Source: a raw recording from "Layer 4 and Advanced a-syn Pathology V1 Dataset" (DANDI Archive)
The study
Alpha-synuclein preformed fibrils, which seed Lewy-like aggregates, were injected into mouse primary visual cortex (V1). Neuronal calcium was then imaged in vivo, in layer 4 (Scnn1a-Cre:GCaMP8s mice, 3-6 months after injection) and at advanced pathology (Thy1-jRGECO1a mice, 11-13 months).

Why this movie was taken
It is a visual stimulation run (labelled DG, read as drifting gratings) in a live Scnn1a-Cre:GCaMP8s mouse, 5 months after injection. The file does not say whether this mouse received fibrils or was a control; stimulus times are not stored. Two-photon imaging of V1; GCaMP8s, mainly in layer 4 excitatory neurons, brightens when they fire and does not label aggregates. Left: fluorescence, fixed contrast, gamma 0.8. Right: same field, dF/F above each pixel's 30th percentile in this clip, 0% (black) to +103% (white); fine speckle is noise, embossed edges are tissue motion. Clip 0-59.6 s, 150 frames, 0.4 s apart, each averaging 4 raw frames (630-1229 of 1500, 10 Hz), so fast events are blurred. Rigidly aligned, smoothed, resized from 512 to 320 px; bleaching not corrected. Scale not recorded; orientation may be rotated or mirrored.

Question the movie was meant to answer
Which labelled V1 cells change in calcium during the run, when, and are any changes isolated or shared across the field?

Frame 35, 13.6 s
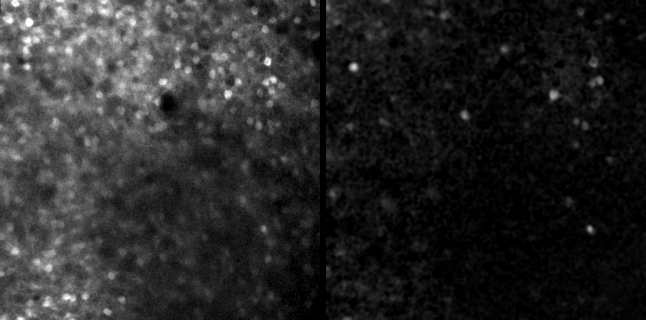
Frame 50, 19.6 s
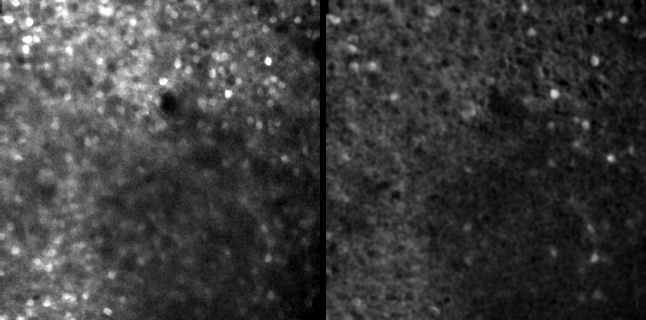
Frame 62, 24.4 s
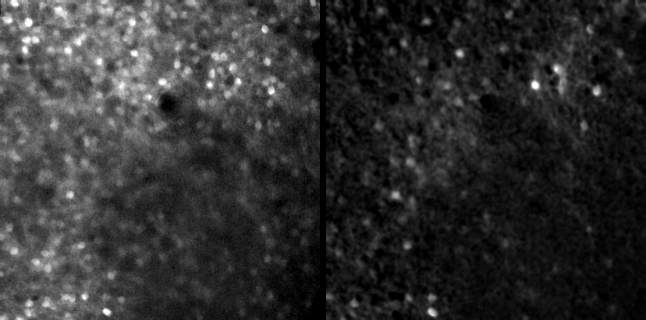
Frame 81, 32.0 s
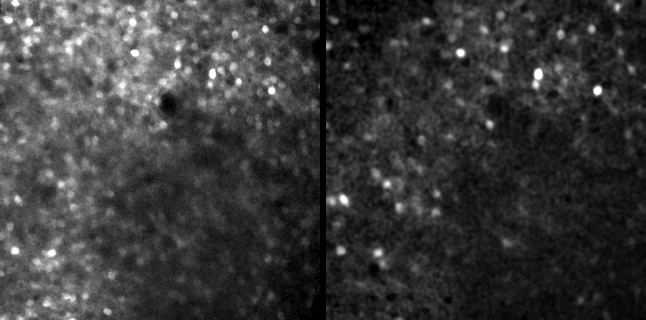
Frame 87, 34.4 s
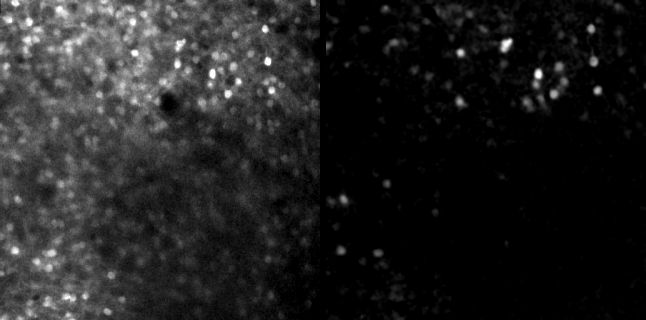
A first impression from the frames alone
One cell switches on three times at the same phase of the 4 s rhythm, as shared calcium falls or is past its peak. The notes place its onsets at 13.6, 17.6 and 33.6 s, separated by 4.0 and 16.0 s, both whole multiples of the 4 s rhythm to within one frame. The sheets show the same position bright at 13.6, 15.2, 18.4, 19.6 and 34.0 s. Each onset comes about 0.8-1.2 s after a shared peak. The top cell does something similar, at 9.6 and 38.0 s, both about 0.8 s after a peak. Inference: these may be late or offset responses, with skipped cycles reflecting non-preferred gratings. That would turn the 'fires while neuropil falls' cells from independent into phase-locked. The match was found after the fact and rests on few events.

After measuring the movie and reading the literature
One cell's claimed beat timing stays unproven
One nerve cell in mouse visual cortex does brighten sharply at two of the three reported times and weakly at the third, but it also rises at other times and its link to the shared 4-second rhythm is not statistically established, whereas one other cell in the same field clearly brightens late in that cycle.

The decisive test cannot be run: the recording holds no grating times, and only 60 s of averaged frames are available. The tests that could be run do not establish phase-locking of the cell the first reader named.

Many labelled cells here follow a shared 4 s beat, which is almost certainly the stimulus. Put on their own acquisition clocks, five of five grating recordings from three mice peak at nearly the same moment (3.97 to 0.47 s into the cycle); the one spontaneous recording has no such rhythm. Scrambling the phase of each cycle, 106 of 250 candidate cells here are locked, and 0 of 250 in the spontaneous run.

The named cell is real. Two of its three reported onsets (13.6 and 33.6 s) are large one-frame steps in raw fluorescence; 17.6 s is weak and followed by a larger step at 18.4 s. The list is incomplete: of six onsets above 2.5 SD, four share the claimed phase and two (6.8 and 18.4 s) do not; an interval-preserving shuffle gives p=0.135. The scramble test gives p about 0.27 in raw fluorescence, with poor agreement between odd and even cycles, but p about 0.10 and good agreement after neuropil subtraction. Of 97 active cells, 15 have three largest steps agreeing to within a frame, against 6.8 expected, so such a match can be found by looking. Shared calcium was briefly rising at the largest event. A weak late bias is possible, about 40%.

The side remark about the top cell fares better. After 9.6 and 38.0 s, which prompted it, six of six further rises fall at the same late phase, and locking holds in raw fluorescence at three ROI sizes (p=0.0001 to 0.0024). Against it, only three of its raw steps exceed 3 SD, and a strict onset test could not include it. At p<=0.002 it is the only late cell of 48 locked here. Three of four other grating movies have one each, only one convincing by eye, in rec_16238773. That is two good cells, too few for a class.

Averaging four frames makes ten bins per cycle, so 'exact multiples' means within about 0.2 s; this helps events look aligned but would not create the steps. Motion, duplicate frames and neuropil subtraction do not explain them.

Whether late means grating offset, a late drift cycle or delay is untested, as is the idea that skipped cycles are non-preferred gratings; no repeating order was found. The nearest paper opened, PMC4537103, reports late responses to grating flashes in layer 2/3. What remains is a small new example. Nothing bears on synuclein: treatment is not recorded.

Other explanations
1. NAMED CELL IS A TRUE OFFSET OR LATE RESPONDER THAT SKIPS NON-PREFERRED GRATINGS. For: 4 of 6 onsets at the phase of the locked top cell; neuropil-subtracted split-half 0.77 to 1.0, p about 0.10. Against: 2 of 6 off phase; raw-F split-half -0.49 to 0.04, p about 0.27; many cells to choose from. Late-biased about 40%; with the skipping explanation as well, under 20%.
2. LATE CELLS FOLLOW A LATE DRIFT CYCLE, OR A DELAYED ON RESPONSE, NOT GRATING OFFSET. Cannot be separated without stimulus times and 10 Hz traces; about even with a true OFF response.
3. NEUROPIL-SUBTRACTION ARTEFACT. Subtracting a falling background could create late rises. Against: main steps are in raw F (726 to 1029; 647 to 1265), and the top cell is locked in raw F (p=0.0001-0.0024 over three ROI sizes). It may, however, account for the named cell's stronger result after subtraction. Under 3% for the big events.
4. PROCESSING OF THE RAW DATA. Four-frame averaging gives 0.4 s bins, exactly 10 per cycle, so 'exact multiples of 4 s' is good only to about +/-0.2 s and is partly quantisation. The 60 s excerpt of a 150 s run limits events. Display clipping (up to 65% of cell pixels) cuts peak height. None would create isolated soma-shaped steps. Motion and duplicate frames: shifts sub-pixel, no duplicates; under 3%.
5. FIBRIL EFFECT. Untestable: this mouse's treatment is not recorded.

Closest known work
NEAREST: PMC4537103 (passages opened). In awake mouse V1 a 17-50 ms grating flash evokes an early and a late response, the late one starting hundreds of ms later. Same: late responses to gratings in V1. Differs: layer 2/3, Fura-2 and patch recording, flashes, and nearly all cells show both phases. Left as new here: only that single cells in a layer 4-targeted line rise late in the grating cycle while most locked neighbours rise early.
PMC6971207 (passages opened): layer 4 Scnn1a-Cre cells, GCaMP6f, phase-reversing gratings; 3 s drifting / 5 s grey for tuning. No offset cells in the passages read.
PMC5519560 (passages opened): grating-driven V1 neuropil, layer 2/3; similar shared signal.
PMC8643497 (passages opened): hyperreactivity in S1 layer 2/3 nine months after striatal fibrils; different area, no phase analysis in what was read.
PMC7092962 (not opened; abstract opening in search results): layer 4 more grating-responsive than superficial layers.
Offset responses in V1 are established knowledge; I found no open paper centred on them.

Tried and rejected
Pooled onset test after neuropil subtraction: weak locking here (R=0.162, p=0.033), not significant in rec_16238778 (p=0.144), and onsets bunched on two bins even in the spontaneous run (p=0.10); not relied on.
Strict raw-F onset test (at least 4 jumps above 3.5 SD): 0-8 cells per movie, none significant; the top cell did not qualify. Too little power, but it is a negative result.
In raw F the top cell has only 3 jumps above 3 SD, all late; its fuller list of late rises needs neuropil subtraction.
A further fold of the named cell's detrended trace, subtracted with a different ROI, also gave p=0.55.
Interval shuffle gives p=1 by construction when all intervals are multiples of 4 s, so cycle-phase scrambling was used; it finds 106 cells here and 0 in the spontaneous run.
My first report cited split-half -0.55 against the named cell; that holds for raw F only and reverses after neuropil subtraction.
A second late cell here (267, 60) has only p=0.02, and rec_16238778's late cell (207, 95) fails p<=0.002; both were dropped. With 106 accepted at FDR 5%, about 5 false ones are expected, so the looser late counts in a check are not evidence of a class. Late cells in rec_16239374 and rec_16239153 pass p<=0.002 but look slow or neuropil-like.
One of 250 spontaneous candidates passes p<=0.002, not late.
Cycle-to-cycle correlation: no repeating order. Field matching failed (best 0.17). 10-36 of 250 candidates per movie lie within 7 px of another, so counts are of candidates, not strictly of cells.

